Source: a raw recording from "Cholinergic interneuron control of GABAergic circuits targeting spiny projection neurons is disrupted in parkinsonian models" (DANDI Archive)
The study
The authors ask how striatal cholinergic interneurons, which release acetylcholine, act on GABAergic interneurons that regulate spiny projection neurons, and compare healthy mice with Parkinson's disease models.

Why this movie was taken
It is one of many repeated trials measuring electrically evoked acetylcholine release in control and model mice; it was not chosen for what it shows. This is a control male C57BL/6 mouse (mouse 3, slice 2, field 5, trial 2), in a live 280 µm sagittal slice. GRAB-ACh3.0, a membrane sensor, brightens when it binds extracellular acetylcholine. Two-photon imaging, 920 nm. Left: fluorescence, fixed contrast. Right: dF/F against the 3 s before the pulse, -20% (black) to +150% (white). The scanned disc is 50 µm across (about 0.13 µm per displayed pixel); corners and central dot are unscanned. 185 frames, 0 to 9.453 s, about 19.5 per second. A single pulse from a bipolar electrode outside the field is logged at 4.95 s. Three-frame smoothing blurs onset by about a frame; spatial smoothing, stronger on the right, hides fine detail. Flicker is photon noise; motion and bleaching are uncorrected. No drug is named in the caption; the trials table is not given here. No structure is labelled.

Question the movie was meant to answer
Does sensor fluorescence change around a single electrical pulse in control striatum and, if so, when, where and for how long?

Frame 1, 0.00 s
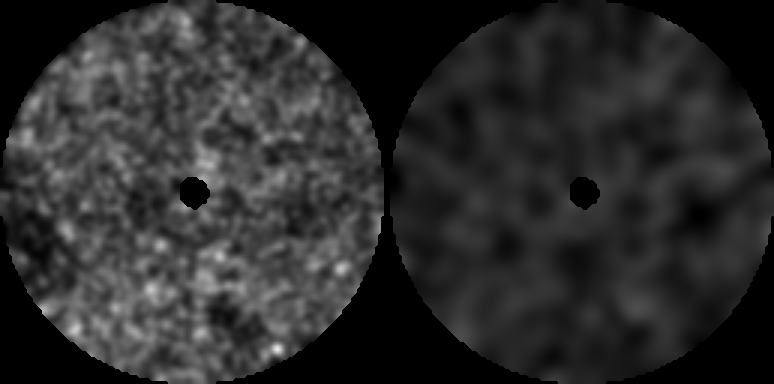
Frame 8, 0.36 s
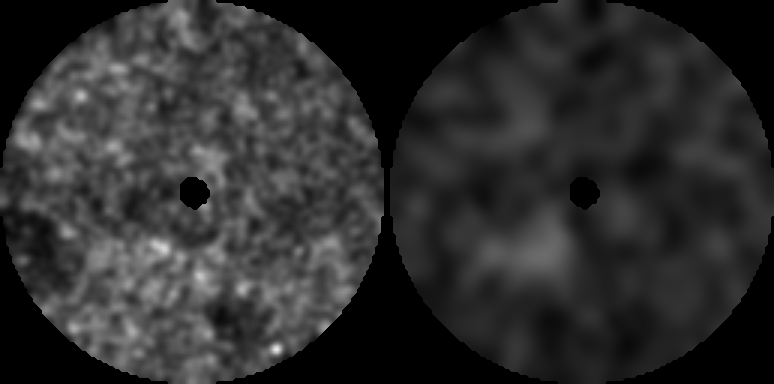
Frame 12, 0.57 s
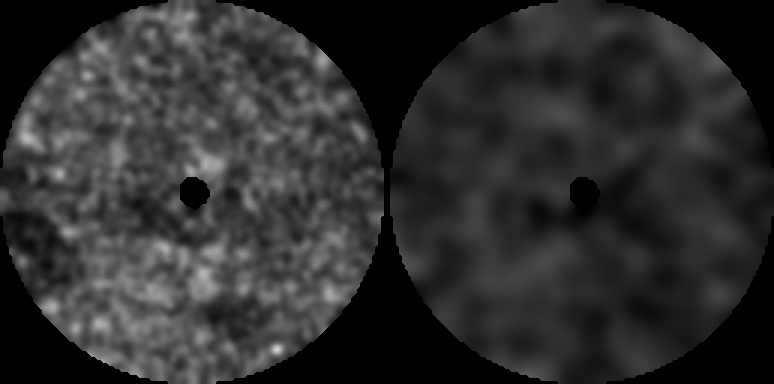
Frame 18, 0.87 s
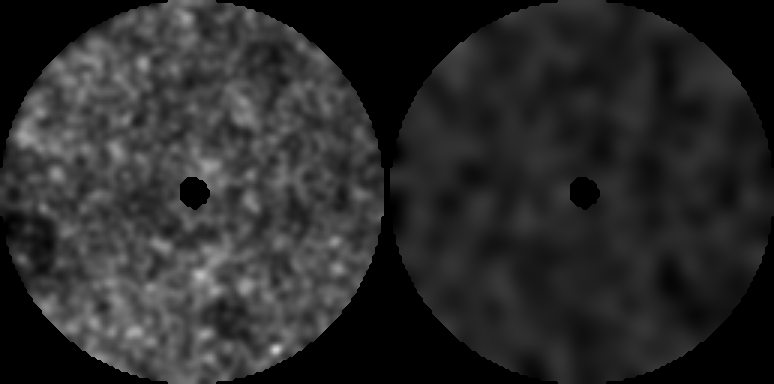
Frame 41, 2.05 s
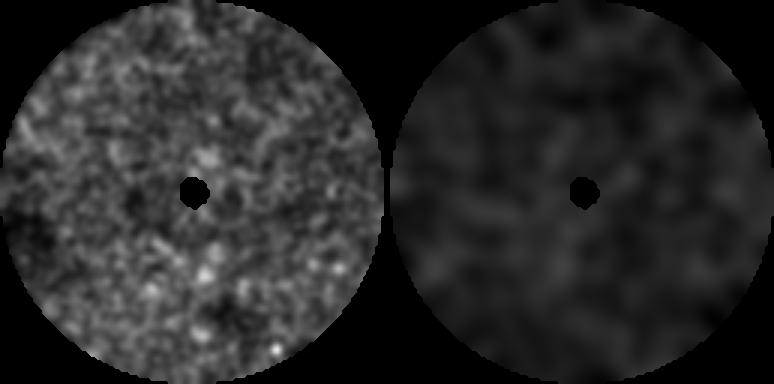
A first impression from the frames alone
Unstimulated, confined acetylcholine-like event more than four seconds before the pulse. Seen: GRAB-ACh3.0 brightens in one patch of about 10 by 13 µm at 0.31 to 0.36 s, peaks near 0.41 s at about +42% dF/F, and is gone by about 0.8 s, while most of the field changes little and the raw texture stays in place. It does not recur in the next 9 s. Established: cholinergic interneurons fire autonomously, so spontaneous release is expected. Inference: a few varicosities of one axon, or a local terminal cluster, released together without the rest of the field. The background describes only evoked release. A spatially confined event matters because tonic cholinergic signalling is often treated as diffuse.

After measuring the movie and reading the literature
Unprompted local acetylcholine-sensor flash in a striatal slice
In a resting slice of mouse striatum, a patch about 10 by 15 micrometres lit up with an acetylcholine sensor for about a third of a second, four and a half seconds before any stimulus; of the six recordings examined one other showed a clear, larger unprompted flash, and no drug was available to prove that either was acetylcholine.

Two of six recordings contain a clear unstimulated sensor transient; only one, this movie, has it as a compact patch. Neither was tested with a blocker, so acetylcholine is an inference, and the one internal test of sensor origin, fine texture, was inconclusive.

Striatal cholinergic interneurons fire unprompted, so release in a resting slice is expected (established knowledge). Its micrometre-scale shape is less clear. Here a patch of neuropil below centre brightens 4.5 s before the pulse, climbs to +43% at frame 9 and is gone by frame 18, against a quiet SD of 3.4%. A separate blob search scores it z 11, twice the runner-up, and a disc placed from its early frames still shows it later. Its half-maximum area is 87 µm2. Its decay, 0.18 s, matches the evoked decay in the same pixels, 0.19 s, and lateral motion is at most 0.06 µm. Smoothing in time cannot make a six-frame event; smoothing in space could merge several smaller spots.

'Confined' needs softening. The rest of the inner field rises 2.8% and an upper-right rim sector 17%, both above every quiet window. The bright centre also drifts left, which only 1.1% of stationary simulated blobs match. These suit a patchy event wider than one spot, though drift also suits floating debris (about 12%).

Among five other movies, one, from a Parkinson's-model mouse, shows an unstimulated transient about 0.7 s before its evoked rise. It is broad rather than compact, and its decay differs from its own evoked response. It seems to move, but the evoked response there has similar lags, so travel is not shown. Four movies show nothing convincing; in one of them the search had little power. No rate or disease difference follows.

Spontaneous release from neighbouring sites is the best account (about 80%). The first reader's few varicosities of one axon is less favoured (about 25%): a neuron that fires repeatedly should light the patch more than once in 9 s, and reported spread from single cholinergic sites elsewhere is near 1 µm (cited in PMC8878708), so many sites or unusual diffusion are needed.

The passages I read of the source paper report evoked responses only. The nearest published result is sparse dopamine events in slices tied to single cholinergic interneurons (PMC10611775). What remains new is a local unstimulated transient seen with an acetylcholine sensor itself. The test is to search all pre-pulse seconds of the dataset, then record unstimulated with tetrodotoxin and a muscarinic antagonist.

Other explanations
1. Patchy or larger cholinergic event only partly inside the 50 µm disc: about 55%, inside the 80%. For: rise of the rest of the field and of the rim, broad event in rec_16208099. Against: most of the field changes only about 3%.
2. A few varicosities of one axon: about 25%, inside the 80%. For: compact focus. Against: no recurrence, second rim site, field-wide rise.
3. Drifting out-of-focus debris or autofluorescence flash: about 12%. For: centroid shift unlikely for a stationary blob (1.1%); texture slope 0.26 against a later baseline but -0.03 against the first six frames, null SD 0.10. Matched evoked decay frames gave only 0.11-0.23, so the test lacks power. Against: evoked-like decay, simultaneous rise elsewhere.
4. Unlogged stimulus or laser-onset response: about 5%. Against: global traces of the five other movies show no such bump at frames 7-13, and the real pulse fills the field. For: falls 0.3 s into the clip, when the baseline is still settling.
5. Focus or motion: about 2%; lateral shift at most 0.06 µm; axial movement not measured.
6. Photon noise spread by smoothing: under 1%.
Processing: the movie is a single plane, not a projection, and is one trial, not an average. The three-frame filter can lengthen an event by about a frame but cannot make one lasting 6-7 frames; spatial smoothing can join several small spots into one patch and widen its outline, so separate micrometre spots cannot be excluded. The clip drops only raw frame 1. Slow early bleaching raises the first second about 5% above baseline, far below 43%.

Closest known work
Nearest: PMC10611775 (opened by keyword). Single interneurons in sagittal slices induce local dopamine release under two-photon imaging, abolished by a nicotinic blocker, with spontaneous events; evoked plus spontaneous occur at about one per minute. In vivo GRAB-ACh3.0 shows travelling acetylcholine waves. Same: sparse local events in slice tied to cholinergic neurons. Differs: the slice sensor reported dopamine; the waves are larger and in vivo. Left as new: an unstimulated, localised transient seen directly with an acetylcholine sensor in slice, in 1 movie of 6 (2 of 6 counting the broad one).
PMC8878708 (opened by keyword): model and review arguing short-range, short-lived acetylcholine; cites Zhu et al. 2020, spread constant about 1 µm, release sites often clustered, entorhinal cortex, evoked.
PMC12711930 (opened by keyword): heterogeneous acetylcholine microdomains in behaving mouse striatum, tiles of about 50 µm.
PMC13214266 (opened by keyword): spatially restricted evoked neuromodulator release, acetylcholine included.
PMC13449880 (opened by keyword): GRAB-ACh3.0 in striatal slices, evoked signals in the passages read.
PMC11905349 and PMC11976267 (opened by keyword): no match for, or no unstimulated acetylcholine events in, the passages returned.
PMC6338468 (abstract only): synchronous cholinergic neuropil calcium in moving mice.

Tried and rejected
Texture test: inconclusive. Travel in rec_16208099: top and upper left lag lower right by 1.1 and 1.4 frames; stationary simulations reach at most 0.8 and 1.7 frames, so only the first lag beats its null, and the electrically evoked response in the same places also lags (0.7 and 1.5 frames), so travel is not claimed. Spontaneous activity depressing the evoked response: rank correlation -0.27 (p 0.02, neighbouring blocks not independent) there, 0.11 (p 0.34) here; not claimed. First blob search was dominated by noisy rim and dim pixels; redone with the rim excluded and simulated events injected. Candidates in rec_16207829 (frame 134) and rec_16207835 (frame 144) were not clear of noise.

